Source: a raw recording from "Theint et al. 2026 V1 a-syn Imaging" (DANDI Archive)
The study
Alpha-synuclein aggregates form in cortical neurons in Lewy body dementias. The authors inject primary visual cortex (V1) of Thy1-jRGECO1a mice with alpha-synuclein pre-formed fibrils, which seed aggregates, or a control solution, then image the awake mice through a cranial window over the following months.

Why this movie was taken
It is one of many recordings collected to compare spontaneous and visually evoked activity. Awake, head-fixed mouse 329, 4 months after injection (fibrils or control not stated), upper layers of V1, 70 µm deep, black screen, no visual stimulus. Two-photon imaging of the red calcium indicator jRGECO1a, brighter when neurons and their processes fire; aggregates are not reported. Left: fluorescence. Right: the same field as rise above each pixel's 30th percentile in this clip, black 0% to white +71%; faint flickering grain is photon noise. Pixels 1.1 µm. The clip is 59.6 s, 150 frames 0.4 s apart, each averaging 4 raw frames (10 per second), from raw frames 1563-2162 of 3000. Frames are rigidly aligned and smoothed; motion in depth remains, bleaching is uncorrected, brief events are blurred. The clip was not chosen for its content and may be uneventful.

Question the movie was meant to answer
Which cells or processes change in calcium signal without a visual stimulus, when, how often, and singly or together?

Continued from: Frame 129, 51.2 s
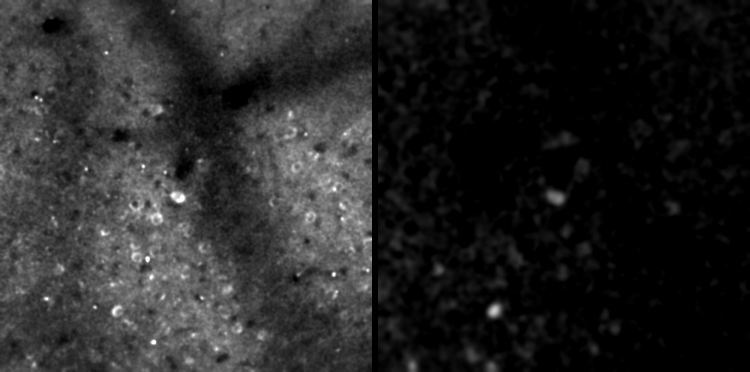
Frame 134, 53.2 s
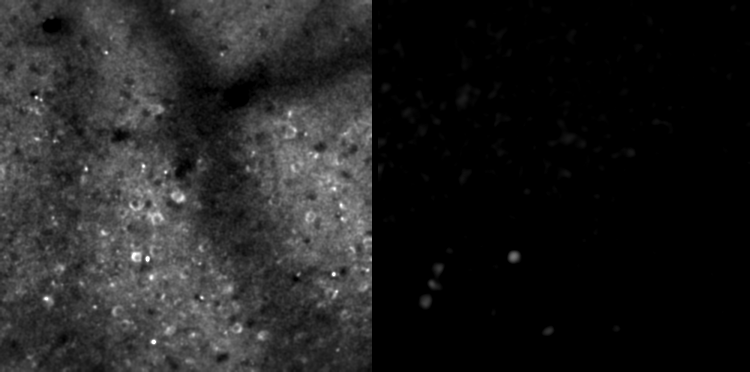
The network falls nearly quiet, then a few neurons and processes fire singly or in a small local group. The bright soma by the vessel and the near-left soma are weak by 51.6 s and near baseline soon after. Both stay visible as rings, so calcium clearance after their bursts is likely. The neuropil sinks with them to its lowest level of the recording so far by 53.2 s, below baseline over more than nine-tenths of the field, a true lull in axonal and dendritic activity because the rings are unchanged.

A layer 2 soma beside a bright punctum, the neuron that burst at 28.4 s, rises at 52.8 s and further at 53.2 s. Its fixed ring and the low neuropil favour repeated spiking. A small neighbouring body peaks at 52.8 s but is gone by 53.2 s, so it need not share that activity.

Toward the left margin, the small body that fired at 1.6, 4.8 and 9.2 s peaks alone at 52.4 s, dims, and returns at 53.2 s with two neighbours. Shared local input could explain this.

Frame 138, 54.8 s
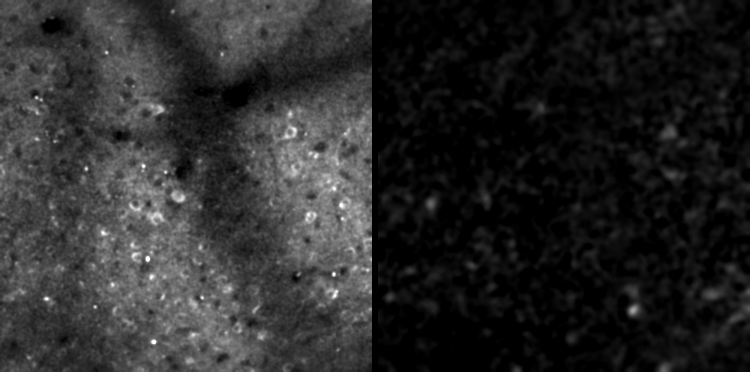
The neuropil jumps from its quietest level by about 20% in one frame at 53.6 s, and several layer 2 neurons fire with it. Two somata toward the left margin reach the top of the scale together, and others rise near the close margin. One of the pair then dims stepwise through 54.4 s to a residue at 54.8 s. Its decay is gradual and does not follow the neuropil, so calcium clearance after a burst fits. Rings and puncta keep most of their contrast through the jump, so shared activity after a lull explains it better than a depth shift.

Near the close margin, a soma weakly raised at 53.2 s peaks at 53.6 s. A neighbour that also fired at 36.0 s takes over at 54.0 and 54.4 s and is down by 54.8 s. One such sequence cannot show coupling. Small bodies nearby flare mainly at 54.4 s, one at the field edge to the top of the scale, and an oblique neurite in that corner stays faintly raised.

The soma beside the punctum holds its rise through 54.4 s, then drops by 54.8 s. The neuropil has mostly fallen back by then.

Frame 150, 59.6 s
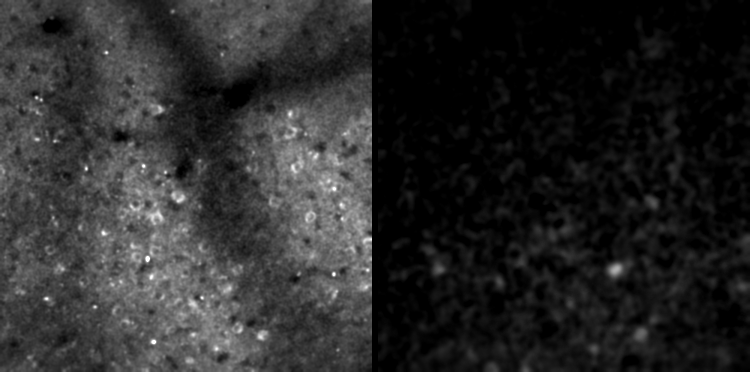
Layer 2 neurons end the clip with more brief bursts, many in cells that have fired before. The near-left soma of 3.2, 16.0 and 24.8 s is up again at 56.0 s. At 56.4 s two bodies at the margin beyond the vessel rise while most neuropil is below baseline, and both are gone by 57.2 s; local firing fits.

The soma near the close margin that was active at 54.0-54.4 s fires again: near baseline at 57.2 s, it is high at 57.6 s, at the top of the scale at 58.0 s and a weak residue at 58.8 s. Such a rise far exceeds the mild neuropil lift, so a spike burst is likely. Two bodies toward the left margin and one beside the brightest rings rise at 58.0 s, then fade. Shared input could link these scattered cells, but one occurrence cannot show an ensemble.

A soma toward the left margin bursts at 59.2 s, and at 59.6 s a body at the edge of the vessel shadow, also active at 37.6 s, flares. A soma near the close margin is up weakly again. Overall, brief bursts in single cells dominate, many cells repeat, and waves of neuropil activity sometimes recruit several at once.

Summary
Upper-layer V1 neurons fire without visual input, probably driven by recurrent and brain-state-dependent activity. Spikes admit calcium, which brightens jRGECO1a in the soma and sometimes its processes, and clearance then dims it. Here most cells rested while about three at a time brightened, usually for no more than 0.8 s at half height, as expected of an indicator whose half-decay in these mice is 0.11-0.18 s (PMC6181368). Strong bursts struck different cells throughout, for example at 3.2, 10.8-11.2, 11.6-12.0, 24.8, 26.4, 28.4, 40.8, 41.6, 43.6-44.0, 48.0 and 58.0 s. Many fired again: one ring beside the vessel at 26.4, 36.0 and 41.6 s, the near-left soma at 3.2, 16.0, 22.8, 24.8 and 56.0 s, and the soma beside a bright punctum at 28.4 and 53.2 s. Superimposed were field-wide neuropil swings of about 6-20% within one frame (2.4, 11.2, 28.8, 46.4, 53.6 s). Resting rings and inactive puncta kept their contrast through these, so shared axonal and dendritic activity is the best explanation and depth movement played little part. Whether arousal or movement drove them is not reported. Neither the injected material nor its effect can be inferred.

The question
Largely answered for this minute. About 110 somata or processes rose clearly at least once on a black screen; among them the typical body rose about three times, and the busiest eight or nine times. These counts depend on the detection threshold and include some processes, and weak events are missed. Most events are single or loosely overlapping. Some firing is shared: about eleven bodies rose at 28.8 s, more than usually coincides by chance, and smaller groups at 4.8-5.2 and 11.6 s came with neuropil rises. A few cells repeated together: three bodies near the near-left corner at 2.0, 4.4-4.8 and 9.2 s, two of them again at 10.0 s, and another three at 8.0-8.4 and 11.6 s. Such repeats exceed those of independently shuffled cells, but one minute cannot establish stable ensembles.

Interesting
1. Processes brightened with their apparent somata at 26.4, 36.0, 41.6 and 46.4 s, suggesting spikes that back-propagate into proximal dendrites. Moderate confidence. A far-left neurite lit up one frame before a spot at the margin in line with it, at 7.2 then 7.6 s and again at 28.4 then 28.8 s. A dendrite leading its own cell, or an input to it, could do this; low confidence. Faster, multi-plane imaging with a structural marker would test continuity and timing.

2. The neuropil can leap from its quietest level by about 20% in 0.4 s (53.6 s) and fall as fast. In mouse V1 such signals sum many axons and dendrites and are coherent over at least 200 µm (PMC5519560). Moderate to high confidence that they are neural here. Recording pupil, running and local field potential would show what drives them, and comparing injection groups would show any relation to treatment.

3. Several very bright puncta stay nearly constant while the neuropil around them swings. They are probably indicator accumulated in lysosomes, which responds poorly to calcium (PMC4846379). High confidence that they are largely inactive, moderate for their identity. Lysosomal staining of the same tissue would test this.

